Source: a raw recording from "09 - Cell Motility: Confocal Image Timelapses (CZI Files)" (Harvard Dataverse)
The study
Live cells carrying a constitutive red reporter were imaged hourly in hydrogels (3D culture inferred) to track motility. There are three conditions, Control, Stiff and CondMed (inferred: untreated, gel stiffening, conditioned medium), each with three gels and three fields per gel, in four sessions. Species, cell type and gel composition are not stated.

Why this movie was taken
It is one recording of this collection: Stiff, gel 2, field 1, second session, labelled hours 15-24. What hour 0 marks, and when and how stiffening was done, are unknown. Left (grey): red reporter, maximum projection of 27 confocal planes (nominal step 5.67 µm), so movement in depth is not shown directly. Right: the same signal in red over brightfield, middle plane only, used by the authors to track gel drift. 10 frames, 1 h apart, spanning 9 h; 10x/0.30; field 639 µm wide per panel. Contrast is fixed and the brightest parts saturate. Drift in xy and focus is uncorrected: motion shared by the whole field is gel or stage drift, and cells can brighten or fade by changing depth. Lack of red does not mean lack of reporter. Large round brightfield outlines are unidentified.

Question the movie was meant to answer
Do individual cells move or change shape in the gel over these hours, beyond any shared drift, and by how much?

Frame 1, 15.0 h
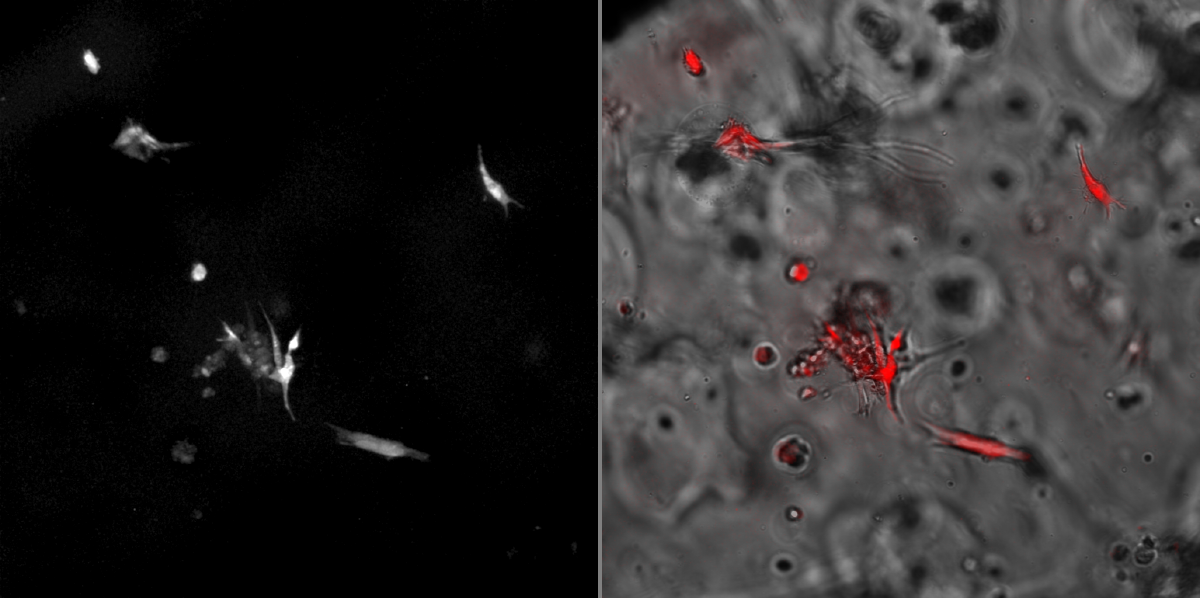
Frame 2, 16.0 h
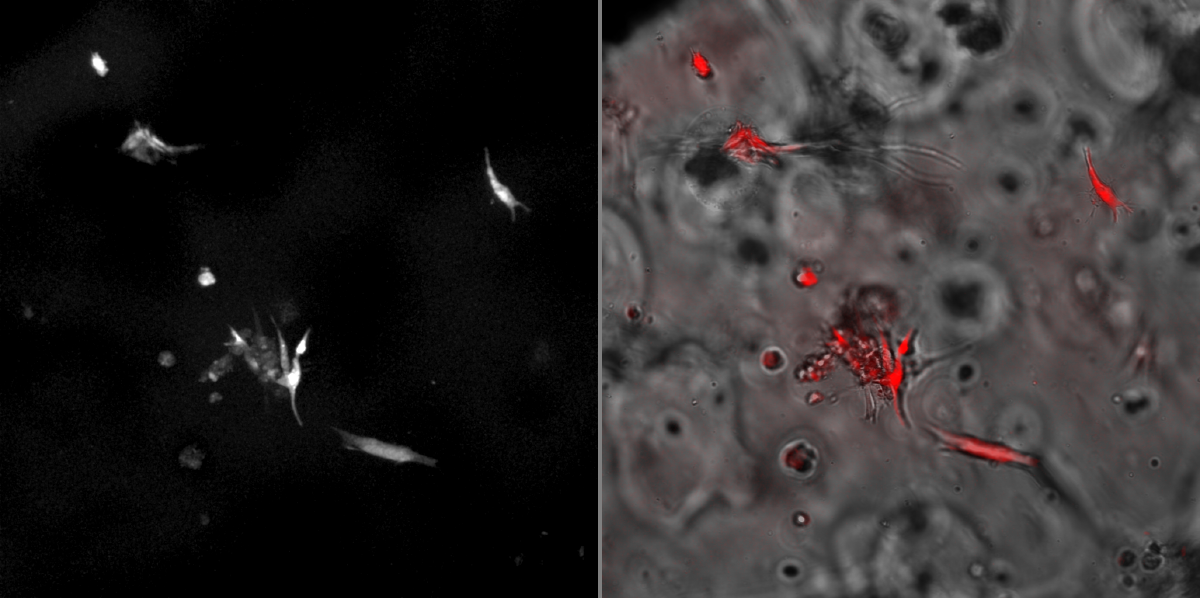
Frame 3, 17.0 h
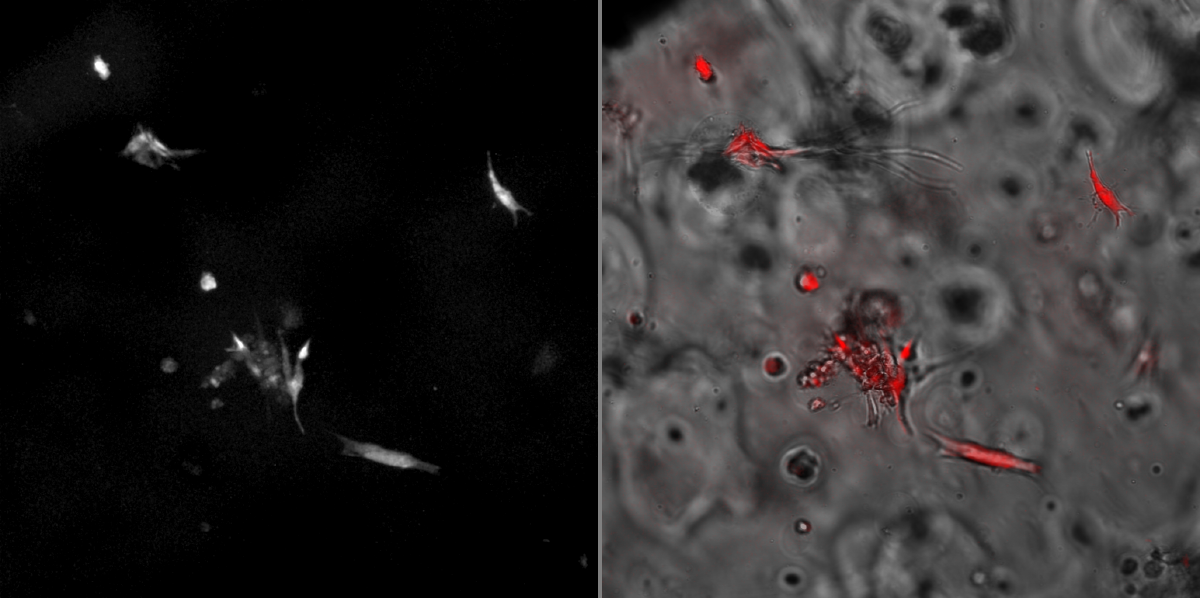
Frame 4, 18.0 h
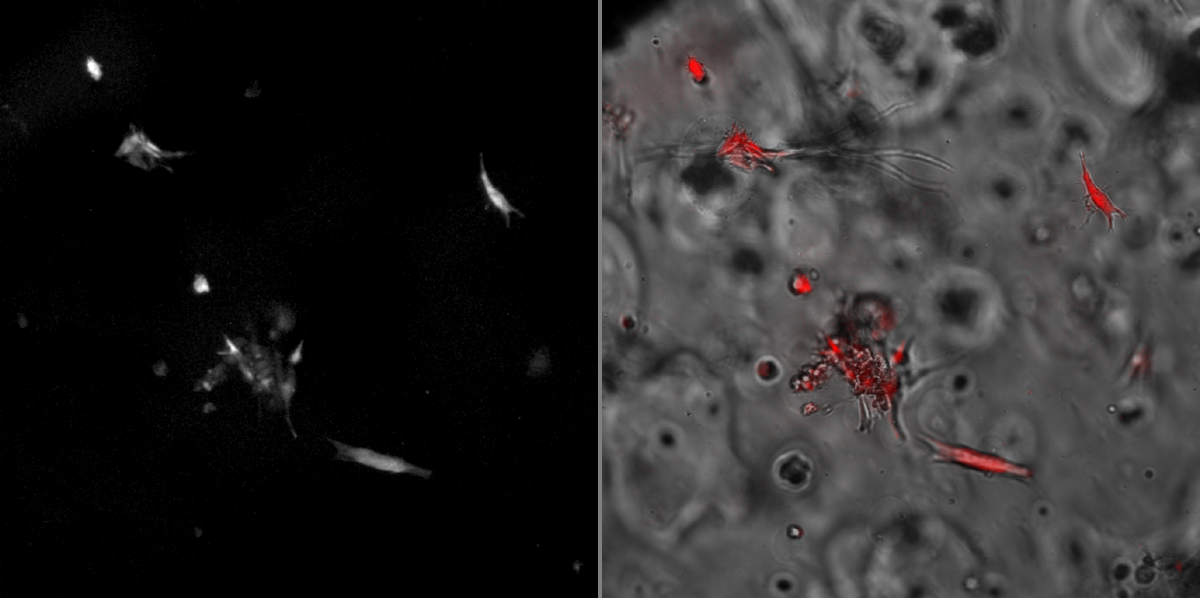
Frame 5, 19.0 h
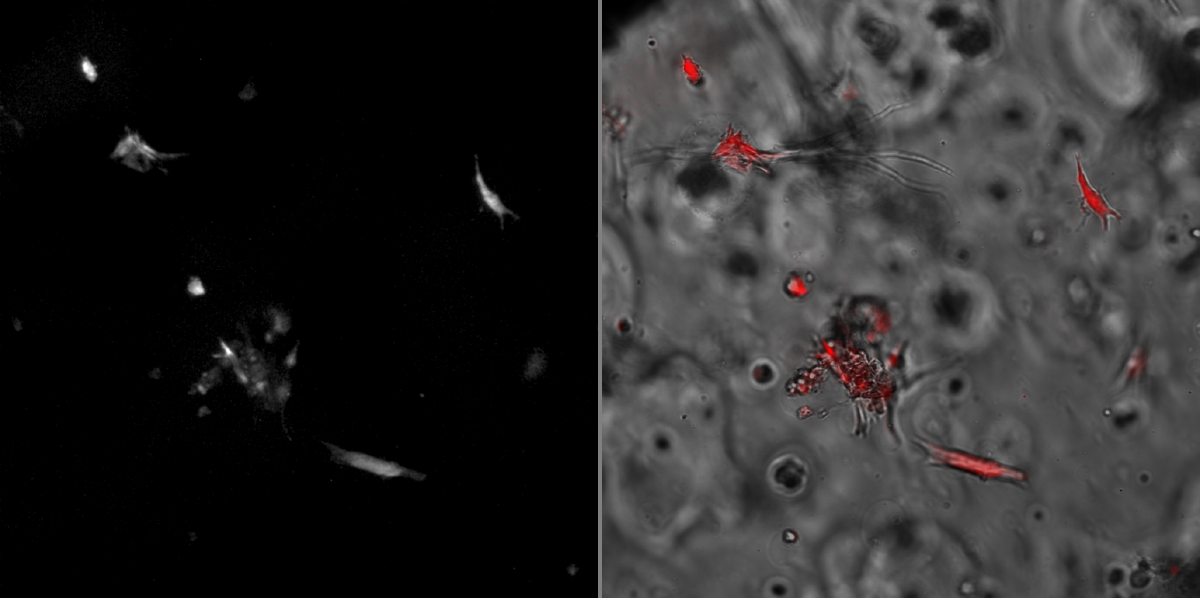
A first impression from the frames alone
A body with no visible reporter stretches, jumps ahead and then slows, leaving the spindle behind. Seen: the body elongates to about 100 µm at 16 h, and by 17 h its centre lies 45-50 µm farther along, leaving a faint thread. It then advances about 14-16 µm an hour to 19 h, while the attached spindle stays fixed relative to the gel. Inference: stretch, rapid release and slowing resemble a cell that elongates, detaches its rear and recoils forward, or one sliding along an existing gap, interface or degraded channel. The burst is far larger than any movement of the reporter cells, so the gel may not be uniformly confining. Because the body is out of focus, a tilting or refocusing object remains possible.

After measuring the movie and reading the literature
Dark body pulls free and moves off
In one movie, a blurred object, probably a cell, touching the tip of a red spindle cell vacated about 70 µm of its length within an hour and was next seen as a short oval farther along, as expected when a migrating cell releases its rear.

This is one event, in one of six movies examined. Three things the full claim needs could not be tested: that the body is a cell, that it is the same object before and after the hour in question, and that its release was elastic.

What is seen is clear enough. After aligning frames on the gel, a dark, tapering, out-of-focus body adjoins the far tip of a red spindle cell at 15 and 16 h. By 17 h its near 70 µm is empty, whatever darkness threshold is used, and an oval lies about 100 µm along the path. It moves about 14 µm, then 7-8 µm, and fades. The spindle stays fixed relative to the gel. Where the oval appears at 17 h there was no such darkness at 16 h.

Two parts of the first reading weaken on measurement. The 16 h length is 32-133 µm depending on threshold because the front tapers, so 'about 100 µm' is only one choice. For the same reason, the images do not decide whether the front stayed while the rear came up, or the whole dark bulk leapt about 70 µm. The later speed was also not a steady 14-16 µm/h.

The brightfield is one plane, not a projection, so the movement is not a projection artefact; but a single plane mixes depth with position. Gel drift in that hour is a few pixels, and three control regions stay at correlations of 0.93-0.99 while this region falls to 0.51. Another Stiff movie shows how drift correction can make a blurred object appear to migrate when it is almost fixed in raw frames; here the body moves in both frames. Refocus of a tilted object, or replacement by a second object, remains possible: the oval lies 9-12 µm off the earlier axis and darkness falls steadily.

The best explanation, about 70%, is an ordinary migration step ending with rear release. Elastic recoil is unsupported: small shifts at the lower edge also occur far from the body, and the nearest bead was hidden at 16 h. The thread and the sharper process at 23-24 h may be a retraction fibre, a path or a spindle protrusion coming into focus. Absence of red on the body says nothing about cell type.

None of five other movies showed a clear equivalent. The record does not mention the event and no paper was found. Rear-end release by fibroblasts in synthetic gel is already described (PMC3857815), as are large steps after stretch in fibrous matrix (PMC6414652). Nothing new in kind remains.

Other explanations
1. Two objects, one leaving in depth and another entering (about 15%). For: off-axis oval, hourly gap, other blurred bodies come and go in the corner at 22 and 24 h. Against: contiguous path, ordered 17-20 h track, no oval there at 16 h.
2. Tilted static object refocusing (about 7%). For: focus creeps (a bead's sharpness falls 7.1 to 2.6). Against: creep is gradual; only this region changes abruptly and the adjoining spindle does not.
3. Drift or parallax of a layer outside the gel (about 3%). Explains the Gel3 look-alike. Against: gel drift at 16-17 h is about (+2,+6) px, the darkest point moves about (+31,+48) px relative to the gel and also moves in raw frames.
4. Debris, fluid or gel fold (about 5%): not excluded.
Sliding along an existing channel is compatible with the main reading and untested. Lack of red cannot show a reporter-negative cell, since the depth is unknown.

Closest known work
Nearest opened: PMC3857815 (passages). Human dermal fibroblasts in synthetic PEG hydrogel move by front extension, attachment, cell body contraction and rear-end release. Same: order of events. Differs: identified cells, 15 min sampling. Left as new: nothing beyond one further, unidentified example.
PMC6414652 (opened): slingshot migration, recoil distance 58.7 ± 21.3 µm after trailing-edge failure. Same: large step after a stationary phase. Differs: deformable fibrous matrix with demonstrated recoil; none shown here.
PMC6863396 (opened): rapid rear retraction in 3D cell-derived matrix, with some fast fibroblasts; differs in matrix and molecular detail.
PMC6627020 (opened): saltatory speed peaks with nuclear recoil in collagen; no nucleus is visible here.
PMC6481819 (opened): Kloxin-laboratory synthetic matrix; passages read concern static morphology and expression.
PMC7984637, PMC11338266, PMC8743577: search results only, not opened.

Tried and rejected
My earlier reading that the front moved only 20-25 µm, so the event was mainly rear release, is withdrawn: it holds at threshold -12 but at -16 the front moves about 72 µm, like the rear. My earlier statement that no neighbouring feature moved by more than 0.5 px is withdrawn: a check already had shifts of about 2 px near the lower edge; a distant template does the same, so they are not specific to the body. Drift or parallax: rejected by gel-frame and raw-frame tracks, with a positive example in another movie. Abrupt field refocus: rejected by controls. Red outline at high gain: none, although other faint blurred red objects show. The 150 µm 2D mask length at 16 h merges with corner objects. Thread length: not measurable by profile. The 22-24 h change near (110,185) is another object.

